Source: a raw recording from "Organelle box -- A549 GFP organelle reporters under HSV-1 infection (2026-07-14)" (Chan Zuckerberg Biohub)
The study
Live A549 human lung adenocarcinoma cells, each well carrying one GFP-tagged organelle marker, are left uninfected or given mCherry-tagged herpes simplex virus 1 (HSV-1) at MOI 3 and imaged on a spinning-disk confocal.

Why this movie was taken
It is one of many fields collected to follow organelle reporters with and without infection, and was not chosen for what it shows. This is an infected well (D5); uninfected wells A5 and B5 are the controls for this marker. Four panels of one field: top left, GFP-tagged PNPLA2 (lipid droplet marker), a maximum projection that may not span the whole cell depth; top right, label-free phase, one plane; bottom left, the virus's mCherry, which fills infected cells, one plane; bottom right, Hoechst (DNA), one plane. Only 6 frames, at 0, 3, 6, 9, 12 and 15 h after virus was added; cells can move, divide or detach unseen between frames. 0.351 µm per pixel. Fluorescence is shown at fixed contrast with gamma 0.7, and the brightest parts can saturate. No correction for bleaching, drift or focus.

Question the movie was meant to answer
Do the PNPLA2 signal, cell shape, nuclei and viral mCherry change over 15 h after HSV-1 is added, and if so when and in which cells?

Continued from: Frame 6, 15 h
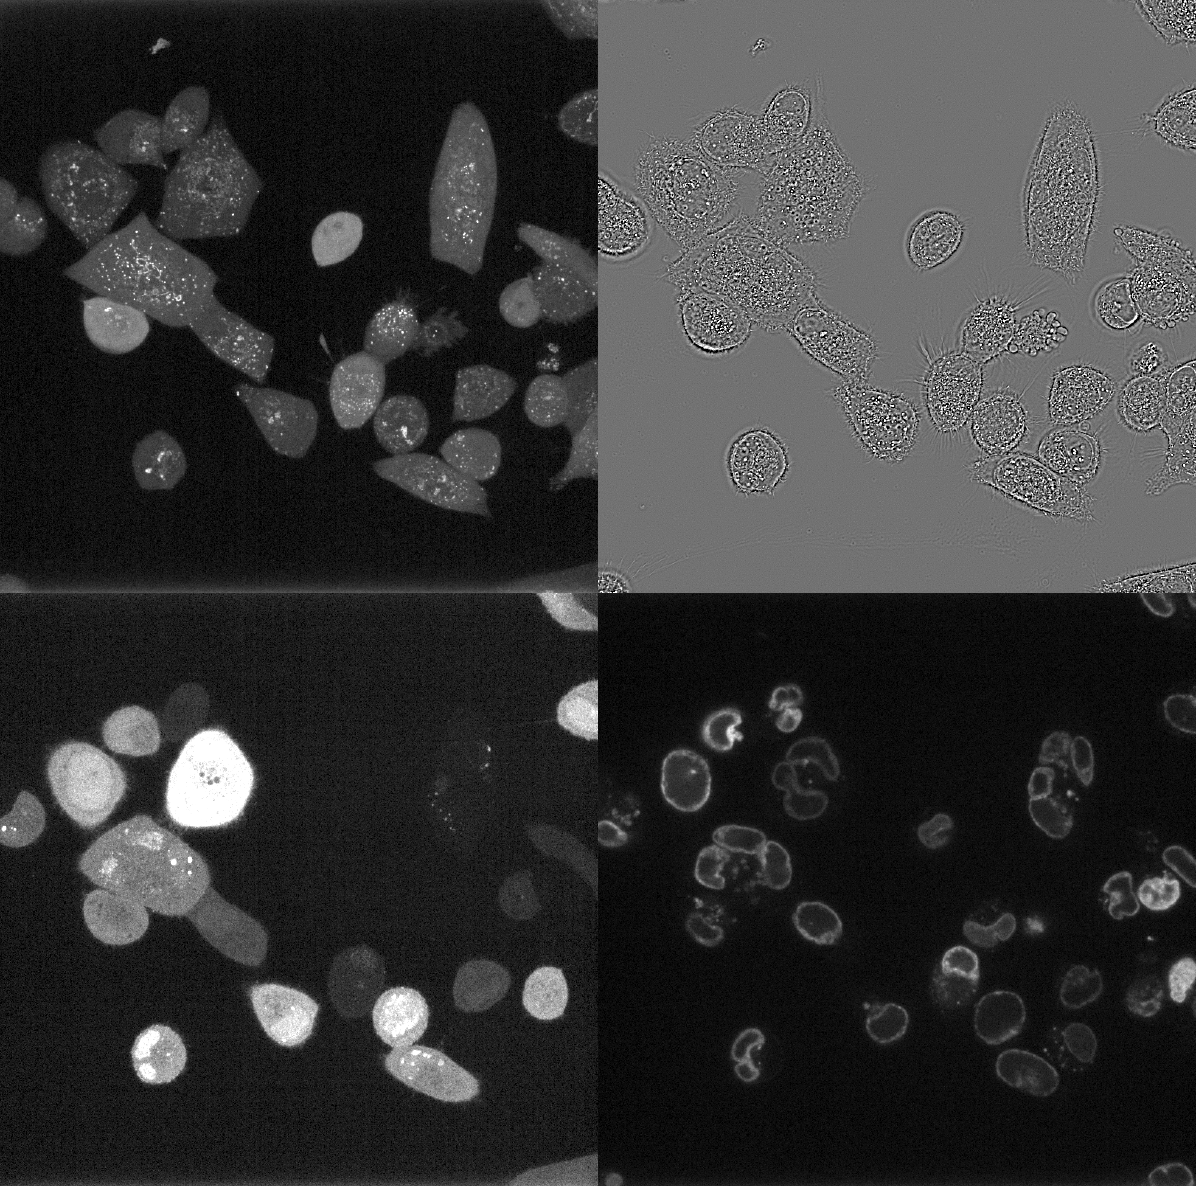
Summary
HSV-1 takes over A549 cells asynchronously. At 0 h the cells are mostly flat and coupled, with PNPLA2 in bright puncta, probably on lipid droplets, and in a diffuse pool. By 3 h one island has come apart into rounded cells, and viral mCherry is just detectable in two cells. Expression spreads from 6 to 15 h, with late cells still switching on at 15 h and several still negative.

Chromatin moves to the nuclear edge convincingly at 6 h, including in cells with faint mCherry, and in many cells by 9 h, probably as viral replication compartments expand. mCherry later concentrates in patches within some nuclei. Cell shape is more reversible: the large early positive cell rounds by 3 h, begins re-spreading by 6 h and is spread by 9 h while accumulating mCherry. Two groups become multinucleated bodies, by 9 and 12 h, probably through fusion. PNPLA2 puncta persist in most positive cells, but in a few they gather into larger clusters from 9 h.

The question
The movie, read against its controls, answers most of it. mCherry clearly rises, from none at 0 h to two cells at 3 h and most by 15 h. Nuclei change clearly too: strongly rimmed nuclei go from about a fifth at 0 h to two thirds at 15 h, usually in mCherry-positive cells but sometimes before visible reporter, whereas the two uninfected fields examined (one each from A5 and B5) stay at about a tenth or less in most frames. Shape changes as a population: cells cover 46% of the field at 0 h, 38% at 3 h and 27% at 15 h, while uninfected cells keep spreading; two further infected fields also shrink. Rounding therefore goes with infection and often precedes the reporter, but some cells re-spread, so it is a poor marker for any one cell. PNPLA2 changes least uniformly: it clusters near nuclei in the isolated and lower-centre cells from 9 h and less strongly in the tapered cell at 12 h. Punctate signal halves by 15 h but falls further in the uninfected fields, so the dimming is no sign of virus-driven loss and could include bleaching.

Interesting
1. PNPLA2 gathers beside nuclei in some advanced cells. In the isolated cell the clusters sit in the cleft between nuclear lobes, mostly outside the mCherry patches; in the lower-centre cell at 15 h one overlies the nucleus, but PNPLA2 is projected, so it may lie above or below. The clustering is clear in these cells, its specificity to infection is not, since uninfected cells also hold clumps of similar size. Test with z-stacks, a neutral-lipid dye, a centrosome marker and lamin staining.

2. Cells within one group seem to merge, one group while mCherry is absent or at most a trace and the other before it is detectable. The first becomes level in mCherry and the second nearly level in PNPLA2 haze, as mixing cytoplasm would. Early glycoprotein-driven fusion could do this. I am fairly confident of merging, less of its cause. Test with mixed cytoplasmic labels, membrane staining and a gB-null virus.

3. Margination and reporter level separate: a small cell in the dispersed group has rimmed, lobed nuclei but its mCherry levels off from 9 h at under a tenth of its large neighbour's. Viral genome dose or host state may limit expression after nuclear remodelling. Host state may matter more widely: at 12 h, cells with more diffuse PNPLA2 tend to have less mCherry in all three infected fields, though host shutoff in advanced cells could produce the same pattern. Other work also finds HSV-1 infection highly variable between single cells [PMC6570482]. Test by tracking viral genomes, ICP4 and ICP8 with mCherry in single cells, at shorter intervals.

